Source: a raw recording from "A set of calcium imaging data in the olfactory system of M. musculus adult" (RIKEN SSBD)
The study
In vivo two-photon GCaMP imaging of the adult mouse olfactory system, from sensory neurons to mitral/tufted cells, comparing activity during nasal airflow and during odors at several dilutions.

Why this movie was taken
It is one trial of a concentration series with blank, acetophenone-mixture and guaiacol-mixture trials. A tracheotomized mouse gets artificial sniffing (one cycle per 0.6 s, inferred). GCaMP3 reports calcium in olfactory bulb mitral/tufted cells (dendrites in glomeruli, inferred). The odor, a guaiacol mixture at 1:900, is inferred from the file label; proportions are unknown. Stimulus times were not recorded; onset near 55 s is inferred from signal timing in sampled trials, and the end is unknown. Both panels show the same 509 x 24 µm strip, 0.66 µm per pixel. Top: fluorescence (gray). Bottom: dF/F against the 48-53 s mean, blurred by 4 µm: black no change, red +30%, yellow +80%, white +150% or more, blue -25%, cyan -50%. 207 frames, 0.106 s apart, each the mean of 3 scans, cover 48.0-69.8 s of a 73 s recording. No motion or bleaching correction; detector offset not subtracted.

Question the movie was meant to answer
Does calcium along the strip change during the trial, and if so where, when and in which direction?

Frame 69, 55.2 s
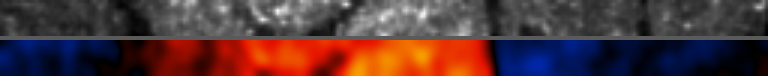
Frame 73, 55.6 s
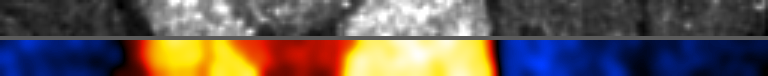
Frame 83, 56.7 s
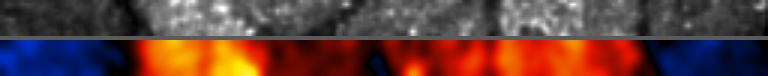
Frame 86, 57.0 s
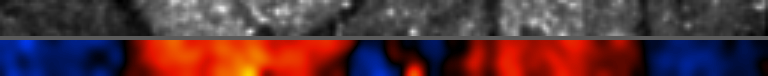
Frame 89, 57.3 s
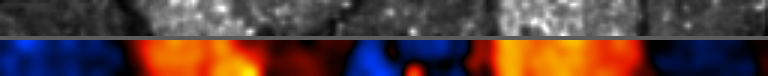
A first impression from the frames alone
One strong odor response turns into silence that outlasts the probable stimulus, then recovers in sniff-sized steps and overshoots. Seen: calcium surges within a frame at 55.2 s and holds near +120% until 55.8 s. It falls below baseline by 57-58 s and stays near -20 to -24% with no measurable sniff rhythm until about 65.4 s. Pulses then return once per sniff, each larger than the last (about -9% at 66.1 s, -2%, +3%, +7%, +17%, +25%, +35% near 69.7 s). Both neighbours keep cycling during the silence. Known: inhibition, presynaptic suppression and receptor-neuron adaptation can all reduce mitral/tufted activity. Inference: silence lasting more than four seconds after the probable end near 61 s, with pulse size and resting level recovering together, suggests a slow state variable that gates airflow drive. Slow recovery of strongly driven sensory neurons is the simplest candidate. The step-like return and overshoot might reflect a threshold or rebound.

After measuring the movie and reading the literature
One glomerulus stays silent after odor probably ends
In one mouse, a single smell-processing unit gave a strong burst at odor onset in all four odor trials viewed, and in all four its responses to sniffs were missing for about four to six and a half seconds after the odor had probably ended; the cause was not tested.

The cause of this silence is untested: no sensory-terminal imaging, stimulus record, repeats or drug test exists in these files, and the one proxy available, longer silence at higher dose, came out against simple sensory adaptation. What follows is one glomerulus in one mouse.

Mitral/tufted dendrites here follow each artificial sniff without odor. With the guaiacol mixture the central glomerulus jumps at 55.2 s, peaks at +121%, crosses baseline at 57.1 s and settles near -22%. Its sniff rhythm falls to about 6% of baseline and begins to return near 65.5 s, growing smoothly to twice its earlier pulse size. Neighbours in the same frames keep cycling, so averaging, blur, motion and bleaching are unlikely causes.

After-odor silence occurs in 4 of 4 odor trials and not in the one blank. It ends at 65.4 to 67.8 s. Several glomeruli change together near 61.3 s, the inferred odor end, giving 4.1 to 6.5 s of after-effect; lingering odor could shorten that. Two parts of the first reading do not generalise: rhythm exceeds baseline at the end in only 2 of 4 trials, and neighbours overshoot too. Recovered phase is close to baseline in 3 of 4 trials; it differs greatly in Acp 1:100, for reasons I did not test.

Some evidence favours lost sensitivity. At the weakest acetophenone dilution, pulses return during late odor and vanish when odor ends (1 of 4 trials): odor could drive the cells, airflow alone could not. A transient seen near 62 s in the blank is missing in all four odor trials, though it may be residue. The far-right region loses its rhythm only in the trial that drove it hard.

Other evidence opposes a general rule. The left-of-centre region is driven about as strongly by acetophenone yet keeps its rhythm in 4 of 4 odor trials; the right regions do so in Acp 1:100. Silence does not lengthen with dose. Nerve-block work shows that breathing-locked bulb activity can survive reduced nasal input. I put sensory recovery at about 50%, with inhibition, presynaptic depression and lingering odor open.

The probable source paper could not be read and may plot these traces. The nearest paper opened, PMC8059884, reports adapting and suppressed glutamate and calcium in the same dendrites. What remains is the loss and regrowth of the airflow rhythm after odor, in one glomerulus: a new case of a known kind. Terminal imaging with airflow and weak-odor probes during the silence would decide.

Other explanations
1. Postsynaptic or lateral inhibition, including inhibition triggered at odor end (about 25%). For: odor-inhibited glomeruli are known, the left glomerulus is suppressed in 4 of 4 odor trials, and drive strength does not predict silence here. Against: the left glomerulus is released near 61.3 s while the central one stays silent; in Acp 1:2700 pulses get through during odor and stop after it, though inhibition starting at odor end would fit that.
2. Presynaptic inhibition or transmitter depletion (about 10%). For: local to one glomerulus. Against: PMC8578712 reports suppressive responses persisting under GABA-B block; not tested here.
3. Odor or residue present until about 65 s, saturating or antagonising receptors (about 15%). For: stimulus end is unrecorded, and slow decays after 61 s occur left of centre (Acp 1:900 and 1:2700) and on the right (Gua). Against: several glomeruli change abruptly near 61.3 s, and weak-dose pulses stop then.
4. Motion, bleaching, saturation or processing: unlikely. Three-scan averaging (0.106 s), 4 um blur and column averaging could weaken a rhythm, but they treat baseline and neighbours identically and both show it. Each trial has its own 48-53 s baseline, so depth is relative; rhythm loss does not depend on it. The excerpt ends at 69.8 s, which truncates recovery. A thin single-plane strip samples only part of the glomerulus.
5. Rebound specific to this glomerulus: not supported (2 of 4 trials, and neighbours also end high).

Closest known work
NEAREST OPENED: PMC8059884 (passages read). Same: mitral/tufted glomerular signals that adapt strongly, more at higher concentration, and suppression below baseline often accompanied by reduced glutamate, with sensory adaptation or receptor inhibition offered as causes. Left as new: loss of the airflow-locked rhythm for seconds after odor and its regrowth, in one glomerulus; their suppression window ran to 500 ms after odor end.
PMC8578712 (passages read): suppression persists under GABA-B block and disappears with glutamate blockers; no long post-odor period.
PMC3578271 (passages read): ON, OFF and INHIBITED juxtaglomerular responses; inhibited ones often return rapidly at odor end.
PMC4585128 (passages read): habituation after 30 s odor, recovery over minutes, attributed to the periphery; tested with odor, not airflow.
PMC8474650 (passages read): bulb contribution to adaptation; cites substantial sensory recovery within 6 s.
PMC3166066 (passages read): nerve lidocaine left breathing-locked bulb activity, which counts against reading silence as lost sensory drive.
PMC13116878 (passages read): airflow contributes to basal glomerular activity.
PMC6597857, PMC8369031, PMC6397952 (passages read): suppression, adaptation and history dependence, no match in the passages. PMC3761593 (Patterson 2013, odor afterimage): not in the open collection. Lecoq 2009: citation only.

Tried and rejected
Rejected: motion, bleaching, saturation, global loss of airflow; silence lengthening with dose; a rule that strong drive alone produces silence (left-of-centre region 4 of 4 and right regions in Acp 1:100 keep their rhythm); overshoot specific to this glomerulus; a clear threshold step in recovery; bleed-through as source of the Acp 1:2700 pulses (uniform amplitude and phase within the glomerulus, opposite phase at the right border). Withdrawn from my first version: that phase is unchanged on recovery (Acp 1:100 differs by about 160 degrees, neighbours unchecked) and that silence lasts about ten seconds in general (1 of 4 trials has pulses during odor). Not run: neighbour phase in Acp 1:100, any trial beyond the five movies listed. Parts of checks were truncated and a check stopped on a file-name error; needed values were recomputed in checks.

